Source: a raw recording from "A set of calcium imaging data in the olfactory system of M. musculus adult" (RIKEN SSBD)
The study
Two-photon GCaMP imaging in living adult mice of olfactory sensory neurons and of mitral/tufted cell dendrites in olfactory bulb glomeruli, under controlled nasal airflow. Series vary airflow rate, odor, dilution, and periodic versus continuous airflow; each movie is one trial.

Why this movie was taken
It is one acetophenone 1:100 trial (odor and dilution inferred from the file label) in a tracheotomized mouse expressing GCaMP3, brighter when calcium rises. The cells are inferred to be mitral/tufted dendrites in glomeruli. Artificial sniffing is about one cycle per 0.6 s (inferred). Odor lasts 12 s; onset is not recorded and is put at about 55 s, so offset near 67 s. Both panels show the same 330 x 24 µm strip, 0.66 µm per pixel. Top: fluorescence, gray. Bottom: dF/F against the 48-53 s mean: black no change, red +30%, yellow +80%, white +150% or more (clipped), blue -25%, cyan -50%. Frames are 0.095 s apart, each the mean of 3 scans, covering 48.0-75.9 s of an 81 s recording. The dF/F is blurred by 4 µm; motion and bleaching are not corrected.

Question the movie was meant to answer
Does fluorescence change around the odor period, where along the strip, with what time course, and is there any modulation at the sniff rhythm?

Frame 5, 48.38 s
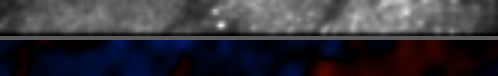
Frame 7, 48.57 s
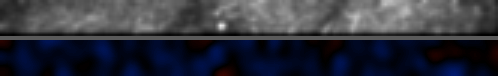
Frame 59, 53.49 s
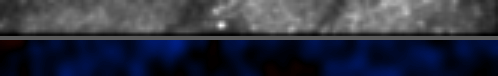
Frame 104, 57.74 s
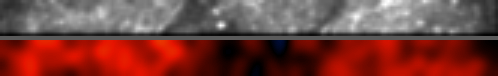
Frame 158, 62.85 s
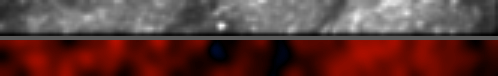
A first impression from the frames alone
The glomeruli are recruited one airflow cycle apart, and the far one dips while the first is already strongly active. First-glomerulus tufts rose at about 55.5 s to +30% within 0.4 s. At 55.94 s the first is strongly up while much of the far glomerulus is slightly below its mean. Far tufts joined at about 56.05 s and are as bright as the first by 56.70 s. This gap is far longer than the resting lag of under 0.1 s and has the opposite order, since far tufts normally lead. The delay therefore looks quantized by the sniff. Causes could be lower receptor sensitivity, a receptor zone reached later, or early inhibition of the far glomerulus by the first. The dip is no deeper than a normal trough, so inhibition is only a guess.

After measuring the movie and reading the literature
One odor glomerulus joins a sniff late
In the one trial available, one smell-processing unit lit up with the first puff of odor, while another about 0.2 mm away showed only its usual clean-air ripple on that puff and lit up strongly on the next one, about half a second later; why is untested.

First the limits: no repeat trial, no change of onset phase, sniff period or concentration, and no valve record was available. The delay is seen in 1 of 1 odor onset; its cause and the idea that sniffs quantize it are untested.

Each glomerulus gathers input from one receptor type. Air pulses alone make the three glomeruli in this strip ripple at 0.60 s, the far one (C) ahead of the first (A) in 11 of 12 pre-odor cycles. At odor onset A climbs from below its mean at 55.38 s to +0.38 at 55.66 s. C makes a small air-like bump (+0.04), sinks to -0.07, then jumps to +0.19 and +0.37 at 56.04 and 56.13 s. In that first cycle 14 of 14 bins in A exceed all 12 earlier cycles, against 1 of 10 in C; B is intermediate, 5 of 7. The gap is 0.47-0.50 s. C leads A by 0.12 s in 19 of 19 later odor cycles, so one missed cycle predicts 0.48 s. The reversed order is thus a missed cycle, not a new phase. But C rises during 46% of each cycle, so a single event is weak proof of quantization.

The dip is an ordinary trough: z -0.45, and 0 of 10 bins below their earlier range. Evidence the other way is one early peak in C, 94 ms before the clock, in 5 of 10 bins; C2 stays in range, and the cycle before was already weak.

Could processing have made this? Each frame averages three scans, so times are good to about 0.1 s, a fifth of the gap; averaging cannot delay one glomerulus and not its neighbor. The crop, gamma and light smoothing act alike along the strip. The delay is in both panels; shifts are sub-pixel and the bright spot is flat in frames 80-85. The excerpt is one trial, and may not be typical.

The likeliest account is that odor or its effect builds over the first sniffs, A crossing threshold on the first and C on the second (peaks grow for three cycles in A and C, two in B). Late odor arrival relative to C's earlier phase is the main rival; inhibition is weakly supported, since C fires strongly a cycle later.

The source paper was not found. The nearest paper opened, PMC8059884, already has glomerulus-specific latencies and facilitating responses over successive inhalations. What is left is a clean one-cycle step between two glomeruli, once.

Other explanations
1. Odor arrived mid-cycle, after C's early phase window but inside A's later one (about 20%). For: C leads A by 0.12 s in odor cycles. Against: A's first rise is not late in its own cycle (55.55 s, 0.66 s before its next at 56.21 s), and C's cycle-2 rise lasts about 0.2 s and overlaps A's, so a partial C response would be expected in cycle 1; only 1 of 10 bins in C exceeds its earlier cycles. Needs the valve record.

2. Inhibition of C by A or other early glomeruli (about 8%). For: C's peak is early, as if cut short while A climbs (5 of 10 bins); suppression of M/T cells of later glomeruli is established (PMC12236928). Against: 0 of 10 bins in C are below all earlier cycles; C fires strongly one cycle later while A is stronger still; the preceding C cycle was already weak. The early peak was picked after seeing the trace. In PMC8059884 suppressed M/T responses nearly always had suppressed glutamate input.

3. Slower odor arrival at C's receptors, by zone or sorption (about 10%). Untested. C's air ripple leads A's, which speaks against late airflow but not against slow odor transport.

4. A delay of about 0.5 s unrelated to the sniff (about 5%). Not excluded by one event.

5. Imaging or processing artefact (under 2%); see the full report.

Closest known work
Nearest: PMC8059884 (passages read). Same: artificial inhalation, M/T tufts, several glomeruli in one field, glomerulus-specific onset latency and facilitating responses over successive sniffs; raising concentration recruits slow rises in weaker glomeruli in awake mice. Differs: mainly glutamate imaging; the passages read do not describe a whole missed first cycle with a strong second. What is left as new is only that one-cycle step between two glomeruli, seen once.

PMC6397951 (passages read). Same: juxtaglomerular calcium may peak in the first odor inhalation or take two or more; onset latency is glomerulus-specific. Differs: interneurons, free breathing, latency spread about 150 ms, not a skipped cycle.

PMC12236928 (passages read). Same: M/T cells of later-activated glomeruli are suppressed by earlier ones. Differs: tens of ms within one sniff, many trials, causal light probing.

PMC6597857 (passages read). Same: artificial inhalation, M/T latency diversity, rare suppression. Differs: single-inhalation analysis.

PMC3610170 (passages read). Same: M/T glomeruli modelled as sniff-triggered responses with amplitude depending on sniff number. Differs: no skipped first sniff in the passages read.

PMC6768483 (passages read): within-sniff timing of receptor-neuron glomeruli in dorsal and lateral bulb, air and odor compared; not across sniffs.

Spors et al. 2006 (PMC6674558) is not in the open collection.

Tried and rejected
- Suppression of C in the first odor cycle: 0 of 10 bins below all 12 earlier cycles, z -0.45 for the region. The same test finds A (14 of 14 bins above) and B (5 of 7 above).
- Robust early truncation of C's ripple: only 5 of 10 bins, not in C2.
- Quantization by the sniff: not shown; C rises for 46% of each odor cycle, so one event hardly discriminates.
- Motion or focus as cause: shifts sub-pixel, bright spot flat in frames 80-85.
- Repeated frames: none.
- Gradual travelling wave across the strip: rejected; onset steps at glomerular borders.
- Lasting phase jump of C with odor: not seen; its phase stays near -0.2 s.

